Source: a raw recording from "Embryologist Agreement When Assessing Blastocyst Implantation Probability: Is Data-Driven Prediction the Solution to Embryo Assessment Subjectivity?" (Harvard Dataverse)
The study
The deposit holds 143 time-lapse recordings, each of one human IVF embryo in a microwell. Its spreadsheets show that embryologists and a model graded the videos for implantation probability, and that three embryologists gave Gardner scores. There are no treatment or control groups. This embryo's grade and outcome are not given here.

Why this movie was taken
It is one of the recordings collected for grading, not chosen to show a particular event, so it may be uneventful. A living embryo is filmed in a round culture microwell of a time-lapse incubator (EmbryoScope-type, inferred). Grey is label-free transmitted light at one focal plane; there is no fluorescent marker. The large ring is the wall of the well. There are 478 frames, about 15 min apart, from 0.3 to 119.6 h on the instrument's clock (zero inferred to be insemination); frame 100 = 25.1 h, 200 = 50.1 h, 300 = 75.2 h, 400 = 100.1 h. Pixel size, insemination method and culture conditions are unknown. No stimulus is recorded. Made from a compressed MP4, shrunk to 360 px, with corner labels blanked, fixed contrast and no registration; abrupt whole-field changes of position, focus or brightness are probably from the instrument or dish handling.

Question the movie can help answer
What visible changes does this embryo go through over the recording, and when?

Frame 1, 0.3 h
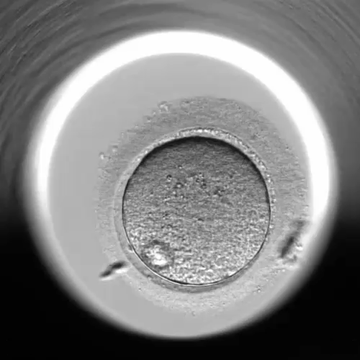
The system is a single human egg, recently inseminated if the clock's zero is right, and it holds everything needed for the first days of development: stored maternal RNAs and proteins, mitochondria and a large cytoplasm. The smooth, dark edge is its plasma membrane, the narrow granular rim around it is probably the perivitelline space, and the broad textured coat outside that is best read as the zona pellucida. Little cumulus remains, only what may be a few attached cells or fragments.

In human eggs generally, sperm entry triggers calcium oscillations that complete meiosis II. A second polar body is released, two pronuclei form, and cleavage then divides the cytoplasm without growth. The embryo's own genome becomes broadly active around the four- to eight-cell stage, before compaction and blastocyst formation. About five days of filming will show how far this embryo gets along that path, and when.

At 0.3 h it is one round cell nearly filling its coat, with no pronuclei or cleavage furrow visible, consistent with a time before pronuclear formation. Small vesicle-like inclusions cluster in the cytoplasm. A refractile patch near the cortex could be an inclusion or a polar body overlapping the egg; one focal plane cannot decide, nor confirm fertilization.

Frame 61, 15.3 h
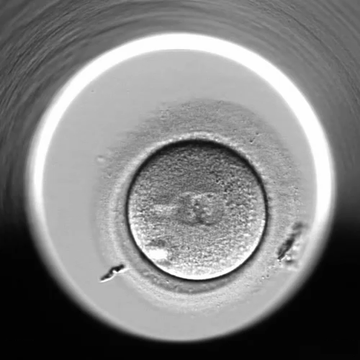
The egg has completed activation and become a zygote, with maternal and paternal chromosomes probably packaged in two separate pronuclei. None is distinct at 5.3 h. One small, round pronucleus is clear by 7.8 h, a second outline joins it by 10.3 h, and by 12.8 h two larger pronuclei lie pressed together near the centre. In human zygotes generally, a sperm-derived microtubule aster draws the pronuclei together while their DNA replicates. The granules inside, many near the shared boundary at 12.8 and 15.3 h, are probably nucleolar precursor bodies.

Two pronuclei now support fertilization, although one focal plane cannot exclude another or assign parental origin. A refractile patch beside the pronuclei, absent at 2.8 h but faintly present by 3.6 h and kept from then on, could be the second polar body seen out of focus through the egg, or a cytoplasmic domain. It appears hours before either pronucleus, the order expected if meiosis II finishes first. The older cortical patch persists, so the first polar body remains possible there. Both pronuclei are still intact at 15.3 h, so the first mitosis has not begun.

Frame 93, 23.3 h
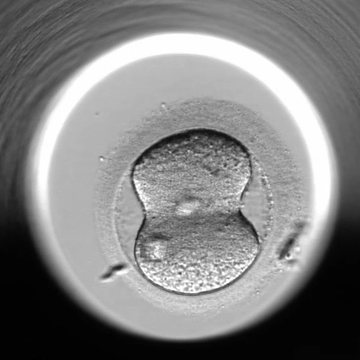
The zygote has gone through its first mitosis and is now in cytokinesis, splitting its stored cytoplasm between two blastomeres. The pronuclei stay pressed together through 19.3 h, their probable nucleolar precursors gathered near the shared boundary, and both are gone by 20.6 h, so their envelopes probably broke down as Cdk1 activity rose. The cell then stays round through 22.1 h, presumably while a spindle that cannot be resolved here aligns and separates the chromosomes.

By 23.3 h the cell has elongated and furrows on both sides toward nearly equal halves, probably driven by an actomyosin ring, with a cytoplasmic bridge still open. The furrow runs roughly along the line that joined the pronuclei, as expected if the spindle formed along their interface. Fluid-filled perivitelline space opens beside it. Both refractile patches outlast the pronuclei; one now lies near the furrow, which keeps an overlying second polar body plausible but unproven.

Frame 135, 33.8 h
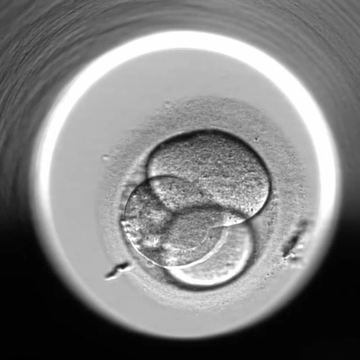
The first division ends in two similar blastomeres, and after about ten hours one of them divides just ahead of its sister. By 25.1 h the cells are separate outlines with a cluster of small blebs or fragments in the cleft, probably cytoplasm pinched off by a contractile cortex during or just after cytokinesis. From about 25.6 h one blastomere slowly distorts, folding a tongue over its sister and a lobe over the fragments; extra outlines are strongest at 26.8 to 27.6 h, and by 28.6 h it is one smooth, whole cell again. The outlines build up and fade over some three hours, whereas the first cleavage here took two or three frames, so a moving, reshaping cell explains them better than a cleavage that reversed. In human embryos such shape changes after the first division are common and last about 4 h on average [PMC6521525], probably while the cortical cytoskeleton reorganizes.

From 28.6 to 33.6 h the pair changes little along a broad contact, presumably replicating DNA and preparing for mitosis. By 33.8 h two smaller overlapping cells replace the lower blastomere while its sister stays large, consistent with a three-cell stage. A refractile patch is faint in that blastomere at 25.1 h and clear there from 28.6 h, which fits an inclusion the cell inherited, though a polar body lying over it remains possible.

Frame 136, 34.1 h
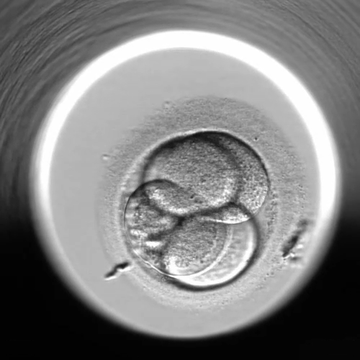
The second blastomere now appears to be in cytokinesis, taking the embryo from three cells toward four. At 33.8 h it was one broad, evenly granular cell. One frame later, about 15 min, a curved dark boundary crosses it, with one rounded cell lying over another that shows as a crescent along the outer side. The furrow probably closes quickly under an actomyosin ring after a spindle too faint to see here has separated the chromosomes. The overlap suggests the division axis is tilted out of the focal plane, so the daughters' relative sizes cannot be judged.

The earlier pair of daughters keeps its overlapping outlines, which strengthens the three-cell reading at 33.8 h. Both parent cells were still whole at 33.6 h, so the sisters divided within about half an hour of each other, which means their cell cycles were closely matched. Small fragments or folds remain beside the first pair. Whether the new boundary is a completed division still depends on its persisting.

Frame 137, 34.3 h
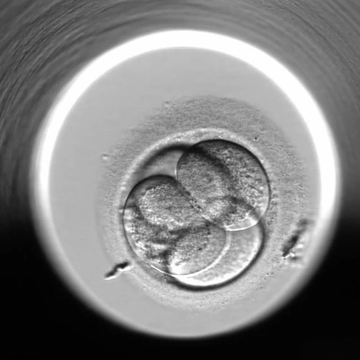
The embryo now looks like four cells, as the later-dividing blastomere appears to finish cytokinesis. The crescent that showed one frame ago is now part of a complete, sharply outlined round daughter. Its probable sister lies out of focus, traced by a dark arc that emerges beside it and continues as a shadow across it. The persistence of these overlapping outlines strengthens the division reading. After the ring closes, cortical tension probably rounds each daughter.

The earlier-divided pair has also shifted: the cell next to the new cleft shows a fuller, smoother contour, and its sister remains a blurred crescent behind it. With two cells in focus and two not, the four are probably stacked roughly as a tetrahedron, the common human arrangement when the second-division axes are not parallel. The rearrangement took about 15 min, probably mechanical repacking within the zona rather than growth. Ruffled folds or fragments persist in the earlier pair, and overlap still prevents comparing cell sizes.

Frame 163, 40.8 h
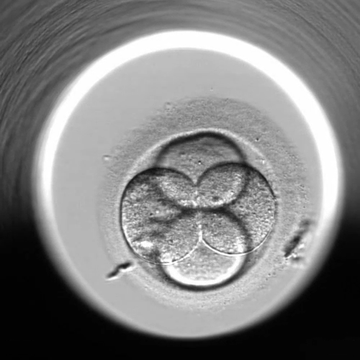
The embryo is in interphase at the four-cell stage, and its blastomeres have settled into a tetrahedron. All four outlines persist for more than six hours with no new furrow, confirming that the second cleavage round was completed. Most of the repacking happens by about 37.6 h: the two in-focus cells shift until they meet side by side, while the two out-of-focus cells move to opposite ends, crossing that axis. By 38.6 h, the out-of-focus pair's shadowed edges meet over the centre, so each cell appears to touch the other three. Only small adjustments follow.

Cortical tension and cell adhesion inside the confining zona probably drive this relaxation. The cells now look similar in size, although focus limits the comparison. Folds or fragments persist beside one cell without clearly spreading. No nuclei are distinct, but the cells are presumably replicating DNA; in human embryos generally, maternal transcripts are being cleared as broader embryonic transcription approaches.

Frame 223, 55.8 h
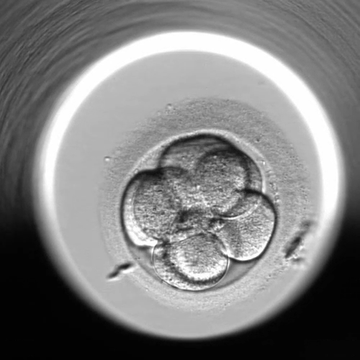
The embryo has passed through most, perhaps all, of its third cleavage round, dividing the same stored cytoplasm among smaller blastomeres. The four-cell tetrahedron persists through 45.8 h, making that stage at least 11 h long, probably because the cells completed DNA replication and G2 before mitosis. At 45.8 h one blastomere has a ruffled edge, perhaps cortical remodelling before division. By 48.3 h several smaller rounded cells have replaced the tetrahedron, with at least six overlapping outlines, so several cells divided within about 2.5 h.

The cells then repack through 55.8 h, with perivitelline space opening in the gaps between them. About seven or eight cells now seem likely, but stacking prevents an exact count and could hide a late division. Their separate, rounded contours show no clear compaction, so cortical tension probably still outweighs cell-cell adhesion. Small folds or fragments lie in the central cleft. In human embryos generally, this stage overlaps major embryonic genome activation, which these frames cannot report.

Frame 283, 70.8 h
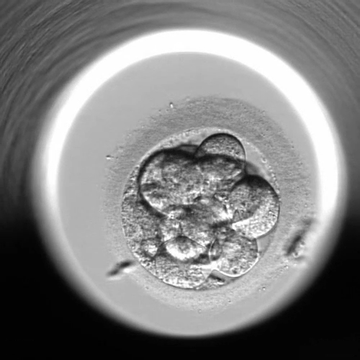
The embryo enters its fourth cleavage round and, in the middle of it, probably loses one blastomere to lysis. From 55.8 to 65.6 h large, smooth cells only shift against one another, so the approximately eight-cell stage lasts about 17 h, probably while they replicate DNA and prepare for mitosis. Between 65.8 and 66.9 h the cells farthest from the largest ones divide, and by about 68 h smaller cells appear throughout, so several divide within little more than two hours. More than eight now seem likely, but overlap prevents a count.

Between 67.1 and 67.3 h the smooth blastomere carrying a refractile patch abruptly loses its sharp dark edge. Coarse granular cytoplasm then fills its place and spreads along the zona into perivitelline space that had been clear, while the patch stays where it was. The edge does not return by 70.8 h, and neighbouring cells keep theirs, so a focus change cannot explain it. Rupture of the plasma membrane fits a lasting change within one 15-min frame; fragmentation during a failed division is the main alternative. The cause is not visible.

The other cells keep dividing, so the damage stays local. Interior boundaries are harder to follow at 70.8 h, but several outer cells remain round and deeply notched, so the embryo has not compacted.

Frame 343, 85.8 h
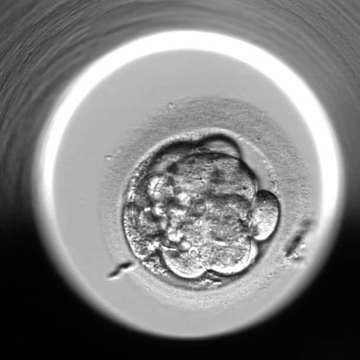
The embryo compacts into a morula, then partly loosens again on one side. At 73.3 h one large blastomere is sharply rounded, and by 75.8 h lumpier outlines replace it, perhaps a further division. Rounded, notched cells persist through 78.3 h; between 80.8 and 83.3 h most flatten together, their boundaries fade and the shared outline becomes shallowly scalloped. E-cadherin adhesion and actomyosin tension at the outer surfaces probably drive this, preparing for inner and outer cell fates.

The outline stays shallowly scalloped until about 84.8 h. By 85.3 h the notches deepen, and by 85.8 h one cell bulges from the mass while a crescent-shaped cell stands out elsewhere on its surface. The bulge forms within about half an hour in a stretch that had been nearly smooth, so it is a cell rounding out of the compacted mass rather than one that never joined. Rounding for mitosis is a likely cause, since dividing cells generally raise cortical tension and loosen their contacts, but expulsion of a cell is also possible.

The granular debris along the zona stays outside the compacting mass. Next to it, one cell carries a ring-like vesicle by about 77.8 h, and a cluster of round and refractile bodies follows. These could be vacuoles in a stressed cell, or fragments; no single expanding blastocoel is evident.

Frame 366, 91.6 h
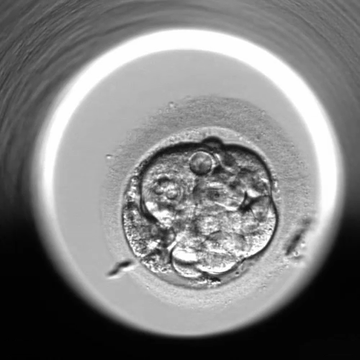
The embryo re-forms the compacted morula after its brief loosening. At 86.1 h two overlapping rounded cells stand out on the shoulder near the bulging cell, where a single crescent stood before, perhaps the products of a division. By 86.8 h these rounded cells border a deep notch, but the bulging cell has already flattened back against the mass. By 87.8 h the notch is shallow, and by 88.8 to 89.6 h the mass again has a nearly continuous outline with faint cell boundaries. Spreading E-cadherin contacts and outer actomyosin tension probably pull the cells back in once rounding ends. The granular debris along the zona stays outside, as does a small round body at the surface from 88.8 h.

From 90.6 h the interior becomes more divided. By 91.6 h an angular gap lies between cells on the side opposite the granular material, and a sharply outlined round vesicle sits near the surface. The gap could be early fluid accumulation, generally driven by Na+/K+-ATPase behind tight junctions, or a contact reopening; the vesicle may be a vacuole. Neither yet establishes a blastocoel.

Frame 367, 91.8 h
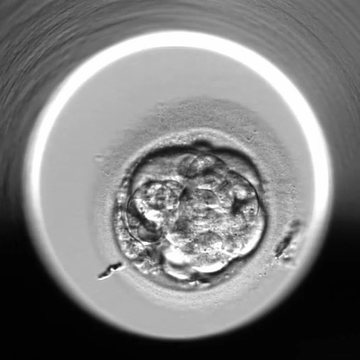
The embryo shows no clear new developmental step in these 15 minutes. The well shifts and the focal plane probably changes with it, so this frame mostly offers a different optical slice of the same partly compacted morula. The outer contour, the surface body and the granular material along the zona all stay in place relative to one another, and the round vesicle has probably blurred rather than collapsed.

The new slice shows thin, curved cell borders lying inside the darker outer outline, with smoother crescents between them along the upper shoulders. These crescents could be overlying cells seen out of focus or fluid-filled space, so they do not yet show cavitation. The rounded borders do suggest that cells keep some individual curvature beneath the continuous contour, making compaction less complete than the last note implied.

The angular gap persists at the same site despite the refocus, which supports a real intercellular space. It has not clearly enlarged, so fluid pumping remains unproven.

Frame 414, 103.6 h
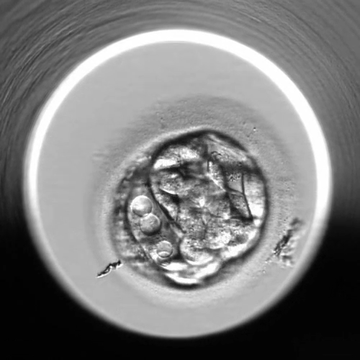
The embryo is probably starting to cavitate, but fluid seems to be collecting in separate spaces rather than one blastocoel. Beside the granular material, one smooth-walled compartment persists from 91.8 h. By 99.6 h it holds several sharply round, clear vesicles, and three remain clear at 103.6 h. They are probably vacuoles in a swollen cell, though vesicles inside an early cavity are also possible.

Next to it, the smooth shoulder reaches the zona through 99.6 h, then draws back by 101.6 h, leaving a deep notch. This supports a fluid-filled space that partly emptied, perhaps through leaky or reopened junctions, although cell contraction could look similar. Two smooth domes stand out nearby at 101.6 h. By 103.6 h a rounder contour and thin, straight cell borders cross that side, as if outer cells are being stretched by fluid pressure or adhesion.

Trophectoderm-like polarity and Na+/K+-ATPase pumping may underlie this. The zona has not clearly thinned, and no inner cell mass is distinct.

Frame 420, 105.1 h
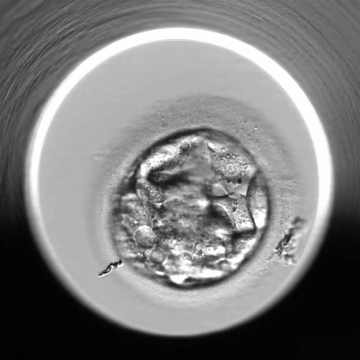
The embryo now appears to be forming and inflating a blastocoel, so the separate spaces seen earlier are probably giving way to a shared cavity. The outer layer pushes outward: the shoulder beside the vacuolated compartment advances toward the zona, the shallow notch on the opposite lower flank fills in, and the outline is nearly round by 104.8 h. Smooth, featureless space opens in the upper interior from 104.3 h. Around it, granular cells spread into thin polygons whose borders meet at sharp junctions, as trophectoderm does when stretched. Na+/K+-ATPase-driven water entry behind tightening junctions probably supplies the pressure.

The vacuolated compartment is squeezed against the zona. Its smooth outline breaks up between 104.3 and 104.6 h, and only two of its three vesicles are recognisable at 105.1 h; the third may have ruptured, collapsed or left focus. The zona has not clearly thinned, and no inner cell mass can be distinguished, so this is an early blastocyst at most.

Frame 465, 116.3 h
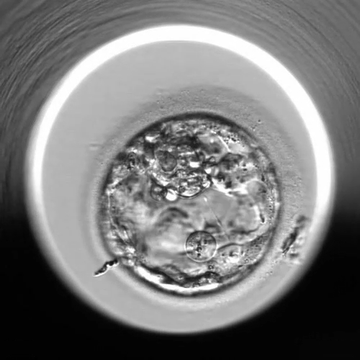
The embryo becomes an expanding blastocyst, but it gets there by filling, contracting and refilling. Its early cavity is still inflated at 105.3 h. One frame later, by 105.6 h, the outer layer pulls away from the zona, and by 106.1 h deep notches cut into both sides and most of the clear space has gone. Fluid probably escaped through a leaking or reopened junction, or was squeezed out by contracting cells; which came first is not visible. The outline is round again by about 107.6 h, so the trophectoderm probably resealed and kept pumping ions, with water following.

Granular cells still fill much of the interior through 108.8 h. By 110.8 h clear space surrounds them, and flattened polygonal cells, one with a probable nucleus, line the wall. Expansion peaks at 114.3 h, pressing the outer layer against a zona that now looks somewhat thinner. In two steps, by 114.6 and 115.6 h, the diameter then falls by roughly 7 to 10%, which for a near-sphere is a loss of about a fifth to a quarter of the volume; it is growing again by 116.3 h. A loss below half the volume counts as a contraction rather than a collapse by one clinical definition [PMC6993169].

The inner clump narrows to a wedge pointing into the cavity at 114.3 h, then appears as a rounded group by 116.3 h, perhaps as stretched contacts release. Its coarse, refractile texture means degenerating cells may be included. Round bodies appear in or over the cavity from 112.6 h, probably unincorporated cells, fragments or vacuoles.

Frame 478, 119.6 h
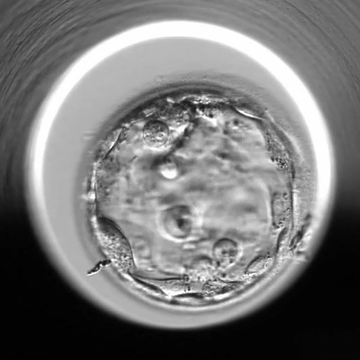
The blastocyst resumes expanding as its trophectoderm probably pumps more fluid into the shared blastocoel. Its outline widens at nearly every step, fastest before about 117.8 h, by roughly 15% overall; for a near-sphere that means about half again the volume. By about 117.3 h it has passed its size before the last contraction, so the leak, if there was one, was resealed. The coat is pressed thinner, with no breach or hatching visible.

The inner clump withdraws as the cavity grows. Strands tying it to the opposite and side walls are gone by 117.3 h, probably released under tension, and by 119.1 h it has flattened against the wall. At 119.6 h only a thin dark band and a vesicle-filled round body remain in focus there, so a compact inner cell mass is not established; it may be small, loose or out of plane.

The trophectoderm thins into wide, flat cells, though one granular cell stays thick and bulges inward from about 117 h. Round bodies persist in the cavity, probably unincorporated cells or fragments. Filming ends with an expanded, unhatched blastocyst.

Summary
A fertilized human egg divides its stored cytoplasm into smaller cells, which then adhere, polarize and pump fluid to build a blastocyst. Here two pronuclei are visible by 10.3 h and gone by about 20.3 h, and the first furrow is clear at 23.3 h. Both sister cells divide between 33.6 and 34.3 h, giving four cells that settle into a tetrahedron. A third round between 46.3 and 48.3 h leaves about seven or eight cells; a fourth runs from about 65.8 to 68 h. During it, between 67.1 and 67.3 h, one blastomere probably lyses, and its granular debris stays along the zona outside the later morula. Most cells compact between 80.8 and 83.3 h, loosen briefly around 85.3 to 86.8 h and compact again by 88.8 h, probably through E-cadherin adhesion and actomyosin tension. Smooth, possibly fluid-filled spaces appear from 91.8 h, and a shared cavity becomes likely by about 105 h. It then contracts sharply by 105.6 h, refills by about 107.6 h, expands, contracts again after 114.3 h and expands once more. Ion pumping and water entry probably drive each refilling. By 119.6 h a stretched trophectoderm surrounds a large blastocoel, the embryo is at least one-third wider than the egg, and the zona is thinned but unbreached. No compact inner cell mass is established.

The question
The movie answers this clearly for the main stages and partly for the details. Pronuclei (10.3 to 20.1 h), first cleavage (23.3 to 25.1 h), four cells (34.3 to 46.3 h), sudden loss of one blastomere's outline (67.3 h), compaction (80.8 to 88.8 h) and the expanded blastocyst (110.8 to 119.6 h) are directly visible, as are two contractions of the blastocyst. Exact cell counts after four cells are not, because blastomeres overlap in one plane, as at 70.8 h. The start of cavitation can only be bracketed between about 91.8 and 105 h, since vacuoles and focus changes resemble fluid spaces. Inner cell mass quality, ploidy and implantation potential cannot be read. The clock's zero is inferred, so intervals are firmer than times after insemination.

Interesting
First, one blastomere loses its edge within a single 15-min frame at 67.3 h, and granular material fills clear perivitelline space around it, yet the rest of the embryo reaches the blastocyst stage. Confidence is high that the cell's outline was lost for good and moderate that the cell lysed rather than fragmented in a failed division; a membrane-integrity dye and nuclear label in research embryos would separate these.

Second, the blastocyst contracts and refills more than once: by 105.6 h, when most of the cavity space disappears, and between 114.3 and 115.6 h, when about a fifth to a quarter of the volume is lost. The shoulder that draws back by 101.6 h may be an earlier, smaller case. Contractions are certain, their cause is not: leaking junctions, cell division in the trophectoderm or active contraction would look alike. Imaging with a fluid tracer, junction labels and a myosin reporter could distinguish them. In other IVF embryos spontaneous collapse is associated with lower euploidy and pregnancy rates [PMC10546075], but that does not predict this embryo's outcome.

Third, overlapping outlines around 26.8 h resolve into two whole cells by 28.6 h. They build up and fade over some three hours, unlike the quick cleavages here, so slow shape change after the first division is more likely than a reversed cleavage. Several focal planes and nuclear counts would test it.

